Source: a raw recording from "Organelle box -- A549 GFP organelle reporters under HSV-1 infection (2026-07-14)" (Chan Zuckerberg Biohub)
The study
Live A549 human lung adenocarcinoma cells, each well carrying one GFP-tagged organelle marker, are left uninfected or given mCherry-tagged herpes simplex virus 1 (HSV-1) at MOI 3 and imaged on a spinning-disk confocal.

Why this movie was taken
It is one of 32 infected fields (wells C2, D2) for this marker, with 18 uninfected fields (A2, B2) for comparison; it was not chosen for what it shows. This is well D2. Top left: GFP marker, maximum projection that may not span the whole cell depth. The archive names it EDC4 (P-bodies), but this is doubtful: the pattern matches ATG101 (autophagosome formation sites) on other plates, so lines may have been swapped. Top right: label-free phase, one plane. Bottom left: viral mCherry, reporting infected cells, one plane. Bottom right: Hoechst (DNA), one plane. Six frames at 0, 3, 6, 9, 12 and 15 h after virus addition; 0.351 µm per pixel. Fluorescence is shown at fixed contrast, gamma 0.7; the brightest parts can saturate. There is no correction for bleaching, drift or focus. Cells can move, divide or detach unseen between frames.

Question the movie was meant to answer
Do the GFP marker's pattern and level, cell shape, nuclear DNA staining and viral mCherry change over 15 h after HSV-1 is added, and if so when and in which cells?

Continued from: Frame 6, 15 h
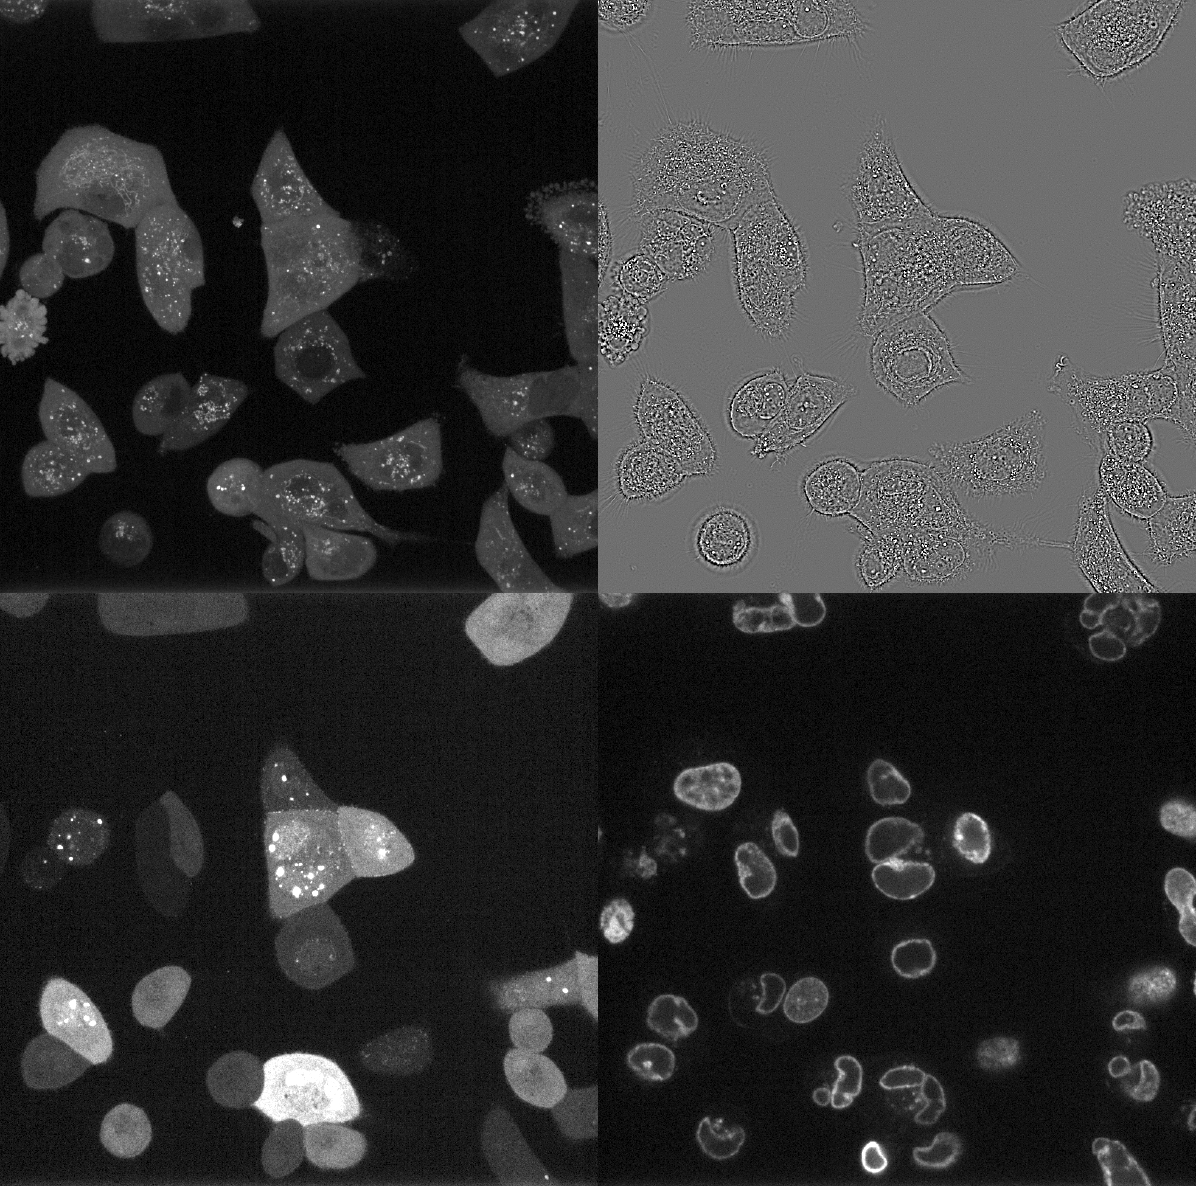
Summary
HSV-1 delivers its genome to the nucleus, where viral transcription, replication and capsid assembly displace host chromatin while the cell fills with viral protein. At 0 h these A549 cells were mostly flat and attached, with textured chromatin and GFP puncta beside the nucleus. By 3 h they had retracted and some had rounded, without detectable mCherry. By 6 h a minority made viral mCherry, and chromatin-poor nuclei had appeared. By 9 h both changes had spread, and some rounded cells had re-elongated. From 12 to 15 h mCherry intensified and, in several cells, concentrated in globules and dots inside the hollowed nuclei, probably assembly sites or aggregates of tagged protein; no virions, egress or cell-to-cell spread are resolved. Infection was asynchronous, as in other HSV-1 work where onset varied by more than 3 h between cells (PMC5671993): the large upper-left cell, the small clustered-puncta cell and some right-edge cells still lacked clear mCherry at 15 h. Most infected cells stayed attached and kept GFP puncta.

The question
The movie answers most of this when set beside three uninfected fields. mCherry is absent at 0 and 3 h, then marks about 8 of 28 nuclei at 6 h, 16 of 28 at 9 h and four-fifths at 15 h; uninfected cells never show it. Chromatin becomes a rim or crescent from 6 h, clearly at 9–15 h, mainly in cells that are or become mCherry-positive; two uninfected fields measured for this showed almost none. Shape changes first: cell cover falls from 67% at 0 h to 56% at 3 h, 44% at 6 h and 35% at 15 h, while uninfected fields rise, two of them to over 90%. Two other infected fields also retract, one of them later, so retraction goes with the infected wells, although single-cell rounding is only loosely linked to mCherry. GFP puncta show no infection-specific loss: their number per nucleus halves here, but also halves in two of three uninfected fields. Diffuse GFP dims by about 30% here, against 0–17% in two uninfected fields over the same time; host shutoff may contribute, but another infected well dimmed less and focus is uncontrolled. Confirmation of the marker is needed, and 3 h sampling limits timing.

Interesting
1. Chromatin often opens before strong reporter signal: the apex cell has a partly opened nucleus at 9 h without clear mCherry, then gains mCherry at 12 h and nuclear puncta at 15 h. Replication may precede abundant tagged protein. Fairly sure for that cell, but not a rule: a right-hand cell is strongly mCherry-positive at 12–15 h over chromatin with no visible hole. Test: ICP8 staining, a polymerase inhibitor and faster imaging.

2. Some cells may be fusing. In the centre, two cells with different GFP levels at 3 h become one outline with two nuclei and even GFP and mCherry at 6 h, and stay so to 15 h; the main lower-island cell also encloses at least two hollowed nuclei from 9 h. Low to moderate confidence: cells can overlap, an uninfected cell can have two nuclei, and the left-hand pair looked uniform at 9 h yet was two cells with unequal mCherry by 12 h. Test: membrane dye and mixing two differently labelled populations.

3. In the mCherry-negative upper-left cell, the GFP marker changes from scattered puncta at 12 h to a meshwork of threads beside the nucleus at 15 h. Sure of the pattern, unsure of cause: stress, an early infection below detection, or recruitment to a membrane network. Test: ER, mitochondrial and LC3 markers, with ICP4 staining.

4. A rounded cell beside the early blebbed cell has a nucleus at 6 h, dispersed DNA granules by 9 h, and mCherry dots over a diffuse signal that rises to 15 h. It is probably dying while infected. Autofluorescence of dying cells is less likely, because the blebbed cell never shows mCherry. Test: caspase and capsid staining.

